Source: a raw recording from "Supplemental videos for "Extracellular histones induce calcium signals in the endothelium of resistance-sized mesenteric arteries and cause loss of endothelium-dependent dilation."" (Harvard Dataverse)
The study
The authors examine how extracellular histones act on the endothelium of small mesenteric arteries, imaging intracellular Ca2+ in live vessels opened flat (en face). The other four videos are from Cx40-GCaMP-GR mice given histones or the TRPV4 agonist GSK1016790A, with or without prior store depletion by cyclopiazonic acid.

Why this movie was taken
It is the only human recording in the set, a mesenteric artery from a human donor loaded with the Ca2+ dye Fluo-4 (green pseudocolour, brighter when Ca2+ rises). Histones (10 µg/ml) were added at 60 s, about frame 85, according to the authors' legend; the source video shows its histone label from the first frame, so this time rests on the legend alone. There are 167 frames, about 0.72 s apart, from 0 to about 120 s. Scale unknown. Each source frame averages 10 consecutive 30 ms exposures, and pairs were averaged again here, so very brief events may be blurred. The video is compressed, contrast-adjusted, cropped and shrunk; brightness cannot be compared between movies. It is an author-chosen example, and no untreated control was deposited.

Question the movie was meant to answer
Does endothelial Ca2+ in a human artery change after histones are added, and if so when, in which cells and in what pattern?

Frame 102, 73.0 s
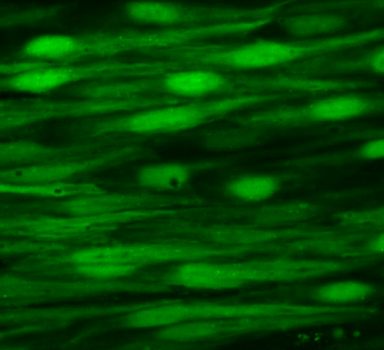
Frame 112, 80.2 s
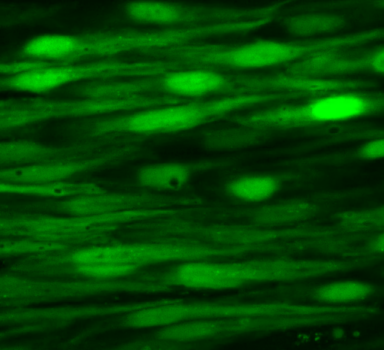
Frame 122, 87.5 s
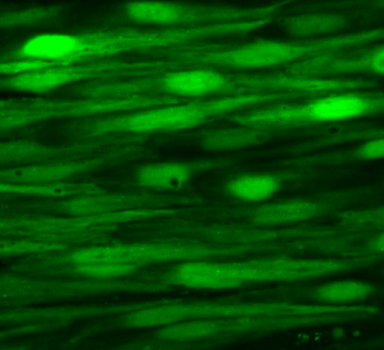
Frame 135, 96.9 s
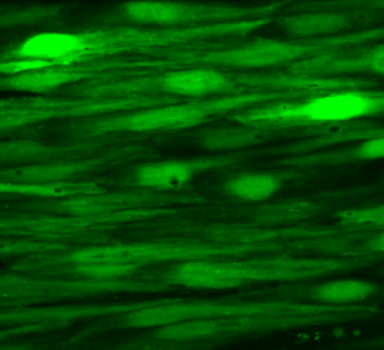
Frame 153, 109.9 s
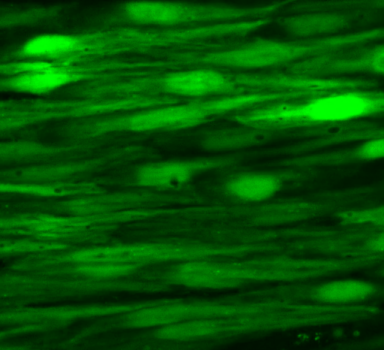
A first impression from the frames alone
A neighbour recruited by the right-hand cell's first firing does not follow its stronger second firing. Seen: when the right-hand cell fires at 78.8-80.2 s, the dim bordering cell jumps within about 1.5 s, reaches about double its rest at 81.7 s, and has mostly faded by 85-87 s. When the right-hand cell fires again at 96.9 s, its long arm is brighter and its nuclear signal lasts longer, yet at 96.9-102.7 s the dim cell shows no comparable rise. Inference: passive spread of Ca2+ or IP3 should follow the larger source, so the neighbour may be refractory (inactivated IP3 receptors, unfilled store), the gap junctions may have closed during the long Ca2+ load, or the first pairing was coincidence. It also argues further against glare. The notes describe both firings but do not compare recruitment.

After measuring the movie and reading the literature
Neighbour jumps at first surge, not second
In one human artery, a dim lining cell brightened about two seconds after a nearby cell's first calcium surge, stayed half-bright, and did not jump again when the nearby cell surged 18 seconds later, but whether the first surge caused the response is unproven.

What is missing comes first. The claim that one cell recruited another rests on 1 pair of cells, 2 surges and 1 vessel. A pairing test over 20 hand-placed ROIs gave 4 of 14 late events with a nearby follower, against 2.0 expected (p = 0.097). No repeat, coupling test or raw data is available.

What is seen is clear. The source cell surges at frame 109. About 2 s later the dim cell roughly doubles, from about 50 to 115, within its own sharp outline. The rise begins inside the cell and spreads to both ends, which glare would not do. It looks like regenerative release within that cell. It does not start at the edge nearest the source.

When the source surges again near frame 134, some 18 s later, the dim cell makes no second jump. Its pattern measures 0.53 before, then 0.55 and 0.53, where the first event is 1.0. Its largest four-frame rise is 5.5, against 68 before and 9.6 in quiet frames. One half shows a slow creep of 0.12 in one fit; other fits and the gap-subtracted signal do not agree on it. A slow rise of up to about 15% remains possible.

One correction changes the meaning. The dim cell had not mostly faded by 85-87 s: it fell to about half of its peak and stayed there to about 113 s. The source had not recovered either, although its second increment was larger in 5 of 5 regions. The comparison is thus between a resting neighbour and a half-activated one.

The most economical reading is a single peak-and-plateau response, with no second jump available so soon. This is known: in cultured human endothelial chains a second peak is absent within 17 s, and an approx. 30 s refractory stage is cited (PMC3531288). In intact arteries, waves are described as regenerative without significant Ca2+ or IP3 diffusion through gap junctions (PMC12243451), so a neighbour need not scale with its sender.

Coincidence or a shared drive is nearly as likely. Five other ROIs also rose at frames 113-119, one of them far away, and opened human arteries show spontaneous whole-cell waves without histones (PMC9040708). Junction closure cannot be separated from refractoriness.

Averaging, clipping and contrast adjustment limit timing and amplitude but would not make the outlined jump or erase an equal second one. The source paper could not be read. What remains as new is one unreplicated example, of low interest.

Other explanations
1. Coincidence or a shared drive such as histones, about 40%. For: pairing not above chance at 5%; a single random event falls within 4 frames after one of the two surges about 10% of the time, before allowing for post-hoc choice. Rises at frames 113-119 also appear in 5 other ROIs, including the far top-left cell at 113, so several cells rose together. The neighbour rose modestly at frame 6 with no detected source event. Against: short lag, proximity.
2. Coupling reduced by the long Ca2+ load, about 10%. Not separable from refractoriness in these pixels.
3. The second surge is a different kind of event (entry, not IP3) and sends no messenger, about 4%. Untestable here.
4. Display or optical artefact, about 1%. Glare raises the strip 121→160 at the second surge but not the neighbour's outlined pattern. Drift up to 0.75 px was corrected; neighbour is unclipped.

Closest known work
Nearest: PMC3531288 (opened passages). Chains of human endothelial cells in culture; a cell hit by a second wave shows no second peak within 17 s, attributed to refractory store release, and a refractory stage of about 30 s is cited. Same: endothelium, missing second response, similar interval. Differs: culture, mechanical stimuli, wave from the other end, partly model-based. Left as new: only one unreplicated example in an intact human artery with histones, with an elevated plateau in the receiver.
PMC12243451 (opened passages): intact resistance arteries; regenerative IP3 waves of repeatable speed, no significant Ca2+ or IP3 diffusion through gap junctions. Weakens the assumption that a neighbour should scale with its sender; no short-interval refractory test in the passages read.
PMC6692577 (opened passages): TRPV4 agonist, slow persistent rises plus waves crossing cell borders; discusses refractory IP3 receptors. Rat, no histones.
PMC10952239 (opened passages): PAR2 multicellular waves with sustained elevation; no refractory test in the passages read.
PMC9040708 (opened passages): opened human arteries show heterogeneous basal transients and whole-cell waves without histones, which makes coincidence plausible.

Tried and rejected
Plain ROI traces alone: rejected because source glare raises nearby regions; template and gap-subtracted signals used instead. Whether the raw data handling could produce the result: pair-averaging blurs timing by about a frame and could hide very brief events, clipping hides the source's true peak, and contrast adjustment distorts amplitude ratios. None would create a multi-frame outlined jump or remove an equal second one. The movie is an author-chosen excerpt, so event frequencies may be unrepresentative. The focus metric varies (6.8-8.4 over frames 113-137) and the largest frame-to-frame jump is at frame 118, so plateau height is less certain than the absence of a second jump.
Test on another touching cell: the large-nucleus cell surges at frame 82. The neighbour's core ROI rises by 0.59 at frame 86, but glare is heavy there; the whole-cell template goes negative, and the right half reaches only 0.18 against SD 0.12. Not decisive.
Second nearby dim cell (y 138, x 232), noticed afterwards: 45.8 at rest, 75.5 at frames 119-121, 73.9 before and 71.1 after the second surge. It also lacks a second step, but its first rise is slow and may be unrelated. Not counted.
Corrected from the earlier draft: the source's second increment is larger in 5 of 5 regions, not merely similar.

